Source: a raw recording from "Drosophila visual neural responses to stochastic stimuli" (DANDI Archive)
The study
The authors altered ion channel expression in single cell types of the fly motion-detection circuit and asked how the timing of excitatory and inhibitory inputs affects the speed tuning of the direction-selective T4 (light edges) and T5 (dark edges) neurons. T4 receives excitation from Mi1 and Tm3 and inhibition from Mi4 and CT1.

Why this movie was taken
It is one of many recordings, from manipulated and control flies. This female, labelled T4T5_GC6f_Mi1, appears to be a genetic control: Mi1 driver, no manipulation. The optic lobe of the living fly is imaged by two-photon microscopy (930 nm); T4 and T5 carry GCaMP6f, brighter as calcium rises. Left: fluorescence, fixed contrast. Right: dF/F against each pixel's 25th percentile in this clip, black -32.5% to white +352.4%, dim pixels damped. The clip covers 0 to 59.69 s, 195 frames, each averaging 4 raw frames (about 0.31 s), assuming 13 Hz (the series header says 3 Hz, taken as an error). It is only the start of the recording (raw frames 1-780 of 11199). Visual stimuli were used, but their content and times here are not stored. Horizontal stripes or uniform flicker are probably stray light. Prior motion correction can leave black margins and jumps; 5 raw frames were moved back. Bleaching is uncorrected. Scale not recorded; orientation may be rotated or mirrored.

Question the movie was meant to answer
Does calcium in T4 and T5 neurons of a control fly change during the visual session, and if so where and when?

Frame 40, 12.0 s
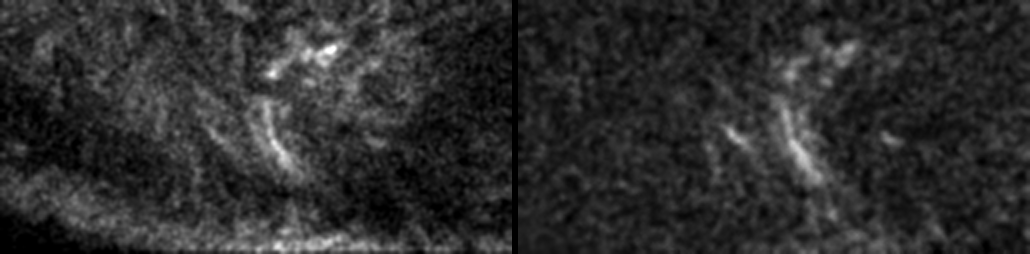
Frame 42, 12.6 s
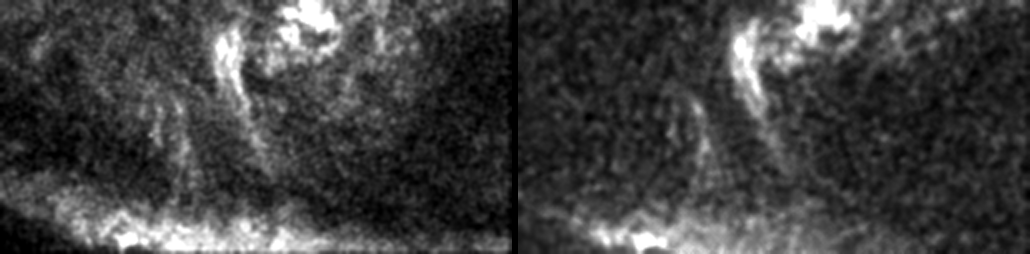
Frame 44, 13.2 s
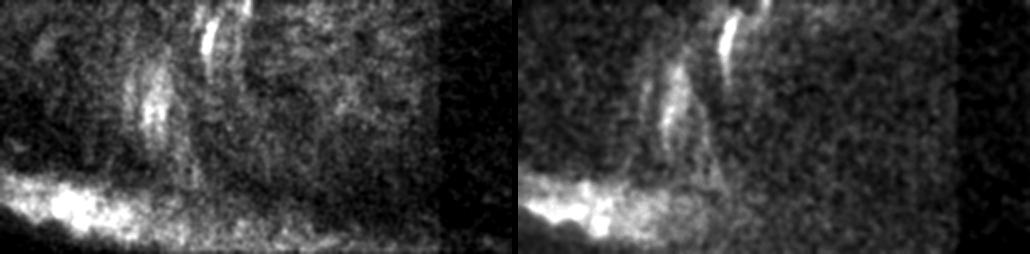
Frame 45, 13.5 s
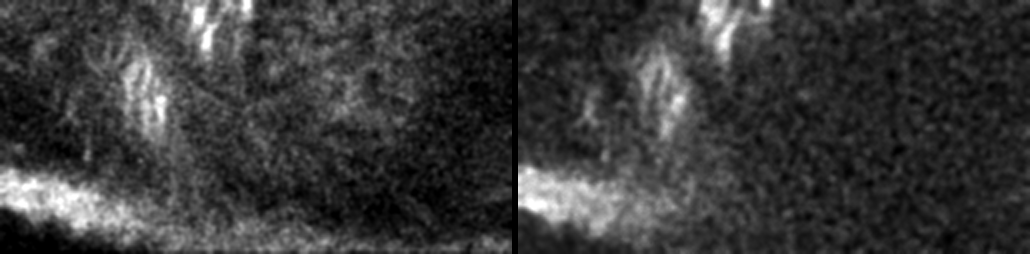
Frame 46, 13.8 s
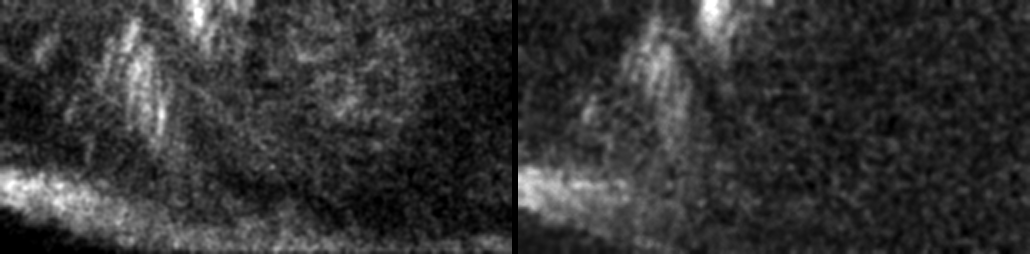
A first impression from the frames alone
Band and both strand groups keep the same alignment in both travel directions. Frames: when the band is active near the end where it leaves the field, the same near and far strand positions are lit in the first wave (13.2 s) and the second (33.5 s). When band activity lies further toward the brighter patch (12.6 s and 33.8-34.2 s), both strand groups are displaced with it in both waves. Both groups respond strongly to both directions. Known: T4/T5 terminals are sorted by preferred direction into lobula plate layers. Inference: if each group were a layer preferring one of these two opposite directions, each should dominate in only one wave. The match fits mixed-subtype axon bundles better, or layers tuned to the orthogonal axis. It bears on the notes' open question about the two groups and suggests a rigid retinotopic link without a large direction-dependent lag.

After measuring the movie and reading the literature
Opposite sweeps reuse the same coarse fly map
When activity swept one way across a fly's motion-detecting cells and came back about 20 seconds later, input layer and fibre bundles lit up in the same coarse arrangement both times, though the fine pattern in the fibres matched less well and whether direction caused that is not settled.

First, what is missing: the clip holds one wave per direction, averaged to 0.31 s frames, without stimulus times, vertical sweeps or subtype labels. Direction cannot be separated from sweep order here, so the layer question cannot be decided.

Seen: in this control fly activity crosses the T4/T5 tissue one way (frames 39-48) and back (107-116). The near and far strand groups keep their coarse alignment with the band: in 8 of 8 wave-1 frames (40-47) their best wave-2 partner is within one frame of the band's (shuffle p=0.0016 and 0.0006). Weak frame 39 fails for the near group. Averaging four raw frames blurs timing but cannot create a reversed path; tissue shift is at most 1 px. The projection into one plane can superimpose fibres of different depth. Mean lag against the band is about 0.1 s or less each way, so a large direction-dependent lag is excluded, a short one is not.

"The same positions" is too strong. Centroids differ by 4-17 px at equal band position. Noise-corrected pattern agreement is 0.90-0.98 in the band but 0.57-0.80 near and 0.63-0.83 far; heavy blurring restores much of it, so the mismatch is mainly fine-scale. Responses lean to wave 1: 0.15 band, 0.30 near, 0.44 far.

Is direction the cause? Evidence is divided. In rec_15982558, the only testable one of five other movies, a repeat of the first direction fits better than the reverse in 3 of 3 frames, but in 2 of 3 after noise correction. Opposite sweeps without band activity match up to 0.84. The wave-1 bias is absent from its strand gap and terminal zone (-0.05, 0.00). Coarse alignment does repeat there.

Inferred: the waves are bright edges in opposite directions exciting T4. Weaker events light the patch, no strands, and only 34 and 88 pixels of the band region against 4599 and 3610, as expected of dark edges and T5. Another laboratory opens recordings with such edges (PMC13211874); the source paper could not be opened.

Nearest known work, PMC6797552, shows that fibres from medulla and lobula to the lobula plate keep their order, which predicts the alignment. PMC7069908 gives four subtypes sorted by layer, and PMC5047565 direction-specific sublayers. What remains is a live view of known order in two flies. The first reader's mixed-bundle reading is plausible for the lower near fan; whole-group opposite-direction layers are unlikely; finer subtype sorting and orthogonal tuning stay open.

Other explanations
1. Whole strand groups are layers preferring opposite directions. Against: both respond to both waves and both lean the same way (0.30, 0.44). 10%.
2. Layers tuned to the orthogonal axis: no vertical sweep is identified, so not testable. 10%.
3. Fine strands within groups differ in direction preference (subtype mixture). For: corrected r 0.57-0.83 against 0.90-0.98 in the band; same-direction repeat better in 3 of 3 raw frames. Against: 2 of 3 after noise correction, and opposite non-band (dark?) sweeps in rec_15982558 match well, up to 0.84 raw in the same region and 0.79 for peak maps. 50%.
4. Wave-1 bias from adaptation, sweep order or edge speed, not direction. Not excluded; the bias is absent in strands and terminals of rec_15982558 (-0.05, 0.00). 45%.
5. Tissue shift or motion correction: shifts at most 1 px against travel up to about 150 px. Under 2% for the main alignment.
6. Centroid offsets come from slow calcium decay pulling the band centroid back, blurred by averaging 4 raw frames. 60%, untested at raw rate.

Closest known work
Nearest: PMC6797552 (opened, passages): EM of the second chiasm; medulla-lobula plate bundles and lobula-lobula plate sheets keep their order. Same: anatomical basis of the alignment. Differs: no activity. Left as new: only seeing it as live activity in one plane, which confirms known order.
PMC5047565 (opened, passages): T4/T5 terminals; four directions activate specific sublayers. Differs: gratings, terminals only.
PMC7069908 (opened, passages): review; T4 answers ON and T5 OFF edges, four subtypes sorted into four layers. Differs: not this measurement.
PMC13211874 (opened, passages): T4/T5 recordings began with ON and OFF edges in four directions for ROI selection. Same: likely protocol type. Differs: other question.
PMC5582866 (not opened; abstract): tuning of all T4/T5 subtypes.

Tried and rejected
Weakened by my own checks: the claim that exact pattern depends on direction (2 of 3 frames after noise correction, strong match between opposite non-band sweeps) and the rise in preference along the path (not reproduced). An earlier draft quoted r 0.82-0.90 for the same-direction repeat; the per-frame bests are 0.59-0.90. In the whole strand/terminal region opposite sweeps reach 0.77, not far below the same-direction 0.87; the band's same-direction repeat is only 0.59 because it is cut off at frame 195. Centroids alone were too coarse; frame-pair correlation and a peak-time sum were added. Not runnable: raw 13 Hz frames, repeated sweeps, vertical sweeps, stimulus times, T4-only or subtype drivers.

